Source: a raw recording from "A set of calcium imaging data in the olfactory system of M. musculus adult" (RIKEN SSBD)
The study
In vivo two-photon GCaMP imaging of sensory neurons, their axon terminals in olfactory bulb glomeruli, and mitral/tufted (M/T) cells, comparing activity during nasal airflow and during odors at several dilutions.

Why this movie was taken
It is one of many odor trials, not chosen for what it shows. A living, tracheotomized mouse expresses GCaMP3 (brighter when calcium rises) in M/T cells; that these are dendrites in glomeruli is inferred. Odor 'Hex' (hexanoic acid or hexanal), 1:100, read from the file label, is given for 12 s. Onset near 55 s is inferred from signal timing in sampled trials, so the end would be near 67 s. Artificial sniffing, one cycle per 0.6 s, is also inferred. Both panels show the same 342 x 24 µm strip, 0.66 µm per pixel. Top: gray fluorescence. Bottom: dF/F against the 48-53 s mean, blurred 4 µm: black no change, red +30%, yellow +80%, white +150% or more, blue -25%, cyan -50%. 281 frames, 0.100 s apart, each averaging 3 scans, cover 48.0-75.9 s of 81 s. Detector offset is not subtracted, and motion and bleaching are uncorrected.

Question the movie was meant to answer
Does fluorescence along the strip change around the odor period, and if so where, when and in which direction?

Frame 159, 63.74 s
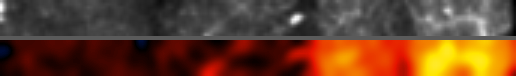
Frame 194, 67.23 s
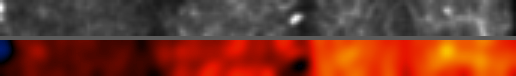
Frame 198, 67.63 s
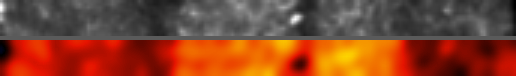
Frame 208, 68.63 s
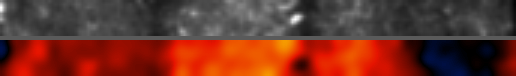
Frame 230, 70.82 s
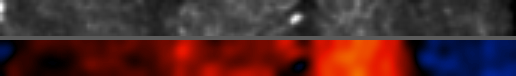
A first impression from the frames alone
Middle-patch M/T tufts respond most strongly after odor offset, beginning within the sniff cycle in which the far unit loses its volley. Seen: calcium signal averages about +10% early in the odor and +25% late, then reaches about +47% at 67.53 s and averages almost +40% over the next second, waning to about +25% by 70.8 s. The far unit falls during the same 0.4 s. The sniff swing stays near its odor-period size, so offset mainly adds a steady component. Notes say three other trials repeat the rise. Inference: release from inhibition, odor-off firing of sensory neurons, receptor antagonism ending as odor dilutes, or altered valve airflow. Simple lateral inhibition fits poorly, because the patch was never held below rest during odor.

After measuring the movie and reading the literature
Weakly driven glomeruli brighten when the smell stops
In four of four repeats in one mouse field, two weakly driven patches of the olfactory bulb brighten to their highest level within three sniff cycles of a smell ending, as a strongly driven patch nearby goes quiet; why they do so was not tested.

The tests that would settle the cause, blank-valve trials, changed durations, flow records, sensory-terminal imaging and GABA block, could not be run. The reading is therefore an observation with an open cause.

In this strip of mouse olfactory bulb, the far-right patch is driven hard by odor and pulses with each 0.6 s cycle. The middle patch already follows the cycle before odor and brightens slowly during it. The first reader said it is brightest after odor ends. That holds in 4 of 4 trials: in the main trial it goes from 27% late in odor to 40% afterwards, and the brightest cycle is the first or second without a far volley. The pooled step exceeds all 5,000 placebo draws. Single trials are less even: after background subtraction 3 of 4 pass and file 19 does not, and in file 20 the rise starts one cycle early. The claim that it begins in the very cycle of the missing volley is thus 3 of 4.

The effect is shared. The left patch steps up in 4 of 4; the more strongly driven patch right of the bright body does not exceed placebo in any. The middle patch is also not one unit: a thin diagonal fibre stands out during odor and loses that excess at its end in 4 of 4, confirmed with held-out masks in 3 of 3. Its absolute brightness hardly changes in two of those three, so its own fall is inferred.

Could processing have made this? Blur, three-scan averaging and colour mapping act alike at all times and cannot create a step locked to odor end. Lateral shift is below 0.1 um. Focus cannot be measured, and the gap, body and edge also rise in 3 of 4 each, so part of the rise may be out-of-focus light.

Release from inhibition is favoured, but only at about 35%. No sustained suppression is seen during odor. Sensory washout effects (30%) and a valve-related airflow change (25%) would look alike; the latter gained weight because both rising patches are sniff-locked before odor, although the right patch is too and does not step.

OFF responses in bulb glomeruli are known but rare (2% of 91 responding regions, PMC3578271). What is left as new is the timing against a neighbour's missing sniff volley in inferred M/T tufts. All trials are one field, one odor and one dilution. The probable source paper could not be opened.

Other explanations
1. Sensory neurons fire more as a strong odor washes out (antagonism or depolarization block ending, non-monotonic dose response, odor-off firing). For: 1:100 odor, decay over seconds; non-monotonic M/T glomeruli are known (PMC11908152). Against: fast start, though washout timing is unknown. About 30%.
2. Valve-related airflow change at odor end. For: both rising patches are sniff-locked before odor (left 7-8%, middle 11-13%, background about 0.5%); off maps match sniff maps; first swing larger; file 20 starts a cycle early. Against: the right patch is also sniff-locked (5-7%) but has no step beyond placebo; rise outlasts many cycles. My earlier argument that the left patch lacks a sniff signal was wrong: that map had been keyed to the middle patch's phase. About 25%.
3. Focus, gain, blood flow or scattered light as the main cause. For: gap, body and edge also rise in 3 of 4 each; middle-patch sharpness falls beyond placebo in files 17 and 19 and rises beyond it in file 20, which may reflect the fading fibre. Against: lateral shift at most 0.07 um, middle rise larger than gap, no step in right patch. About 7%.
4. Brain-state change or other: about 3%.

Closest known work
Nearest: PMC3578271 (opened in passages). Mouse bulb juxtaglomerular cells and glomeruli show OFF responses (3% of responding cells, 2% of 91 responding glomerular regions); changing duration proved that cells follow odor end; 4 of 7 inhibited cells rebounded. Same: calcium rise at odor end in glomeruli. Differs: synthetic dye, not M/T-specific, no artificial-sniff timing. Left as new: a rise in inferred M/T tufts, timed to the sniff cycle against a neighbour's missing volley, with a fibre losing its contrast in the same area.
PMC11908152 (opened in passages): suppressed and non-monotonic M/T glomeruli; no off-rise in passages returned.
PMC8059884, PMC8578712 (opened in passages): diverse glutamate drive to M/T tufts, including slow rises with hexanoic acid; M/T suppression persists under GABA-B block; no off-peak in passages seen.
PMC7335155 (opened in passages): antagonism in sensory neurons, mixtures only.
PMC13116878 (opened in passages): cites the 2017 work for airflow responses in about 50% of sensory and 80% of M/T glomeruli.
PMC8127944 (opened in passages) leaves offset dynamics out. PMC9352350, PMC5890244, PMC4585128, PMC7073388: no relevant off response in the passages.

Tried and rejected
Rejected: lateral motion, repeated frames and saturation as causes; continuation of the slow ramp; response confined to the middle patch. Thresholded body area grew at odor end but a stricter tracker gave a stable position.
Looked for and not found: sustained suppression or smaller sniff swing during odor.
Withdrawn after a check: 'the fibre dims' (only its contrast with adjacent tissue drops reliably); 'left patch lacks a sniff signal'; single-trial strength in file 19; same-cycle start in all four trials. The eye-drawn stripe mask was replaced by held-out masks in files 16, 17 and 19; file 20 is displaced and was not included.

